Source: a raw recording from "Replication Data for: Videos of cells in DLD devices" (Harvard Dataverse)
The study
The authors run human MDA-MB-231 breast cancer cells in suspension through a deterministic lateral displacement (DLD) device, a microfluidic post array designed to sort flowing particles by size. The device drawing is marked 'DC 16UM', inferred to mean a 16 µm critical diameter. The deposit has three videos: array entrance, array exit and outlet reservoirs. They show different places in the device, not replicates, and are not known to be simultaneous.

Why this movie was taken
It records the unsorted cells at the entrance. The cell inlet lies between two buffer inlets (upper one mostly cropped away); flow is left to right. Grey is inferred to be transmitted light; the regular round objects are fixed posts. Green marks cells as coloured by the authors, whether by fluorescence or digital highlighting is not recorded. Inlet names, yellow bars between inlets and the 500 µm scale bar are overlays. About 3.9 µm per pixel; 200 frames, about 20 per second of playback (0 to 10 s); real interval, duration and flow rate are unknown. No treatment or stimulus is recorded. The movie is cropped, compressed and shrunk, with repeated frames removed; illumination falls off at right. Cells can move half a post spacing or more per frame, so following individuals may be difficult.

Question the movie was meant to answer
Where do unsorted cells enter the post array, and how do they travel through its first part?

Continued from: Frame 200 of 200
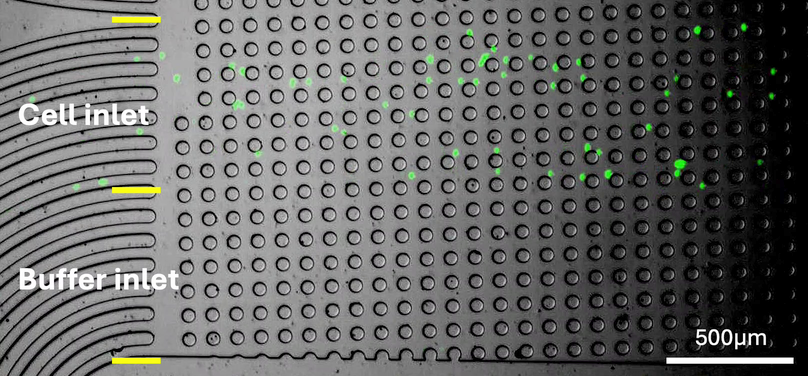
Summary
Laminar flow carries suspended MDA-MB-231 cells passively through the array. In DLD generally, small particles follow the fluid and zigzag between rows, while large ones are pushed by posts along the tilted rows. Throughout the movie (0–10 s of playback; real time unknown), cells arrived in uneven pulses whose position across the inlet also shifted, although the flow itself was steady, so the suspension was probably patchy upstream. Lane set speed: cells near mid-gap moved about two columns per frame and those beside posts well under one, whether small or large. I saw no convincing lasting adhesion to posts. Several probable groups of attached cells rode the upper side of one row for about twenty columns or more (around 0.7–2.6, 7.3–9.4 and 8.3–9.6 s). A cluster and two pairs ran mid-gap, then slowed and stayed above the row that rose to meet them (2.7–3.8, 4.5–5.6 and 5.3–6.3 s). Many single cells slipped beneath rows instead (clear examples at 6.0–6.9 s). By 10 s the population remained a broad band with no visible overall separation.

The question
The movie answers mostly. Where cells enter is clear: they come almost entirely from the cell inlet, across much of its width but unevenly, and the lower buffer region stays nearly empty (frames 1, 83, 124, 200). The exceptions are one faint cell about a row below the boundary (frames 107–111) and one stray mark along the bottom wall (frames 133–145). The upper boundary is mostly cropped. As for how they travel, single cells mostly follow the flow, losing about one row in 25 columns, while larger marks tend to stay above their row. Among automatically tracked marks that had come close above a row, 64 of 112 small ones passed beneath it within about five columns, against 6 of 28 with at least 1.4 times the typical marked area. Size-dependent routing is therefore already visible, but overlapping: some single cells also hold a row, and one large patch slips under a post near the end. Marked area is only a proxy for cell size, some tracks may be mislinked, and the tilt gives only about one row spacing of separation over this view, so sorting efficiency cannot be judged here.

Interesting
First, some groups stay whole past twenty or more posts while others part within frames. MDA-MB-231 cells lack E-cadherin (PMC6875428), so lasting groups could reflect other adhesion, sticky DNA or incomplete dissociation. I am fairly sure some are cohesive. Since DLD has been used to isolate tumour cell clusters (PMC5446400), such clumps could enrich the bumped outlet. Two-colour cell mixing, nuclear staining, and DNase or EDTA treatment would show what holds them.

Second, many single cells pass beneath rows although MDA-MB-231 cells imaged elsewhere were about 18–22 µm (PMC10786721), above the marked 16 µm. The posts seen here, about 43 µm apart and tilted about 3° to the wall, give roughly 14 µm by the usual formula (quoted in PMC10043002). Soft cells may squeeze and act smaller, these cells may be smaller, or streamline position may decide. I am fairly sure of the behaviour but not its cause. High-speed imaging with measured diameters, comparing live cells, fixed cells and rigid beads, would separate these.

Third, cells arrive in clumpy pulses although the flow is steady, perhaps because they settle or aggregate before the inlet. Uneven supply is well supported; its cause is a guess. Imaging the reservoir and tubing, with density-matched medium and gentle stirring, would test it.

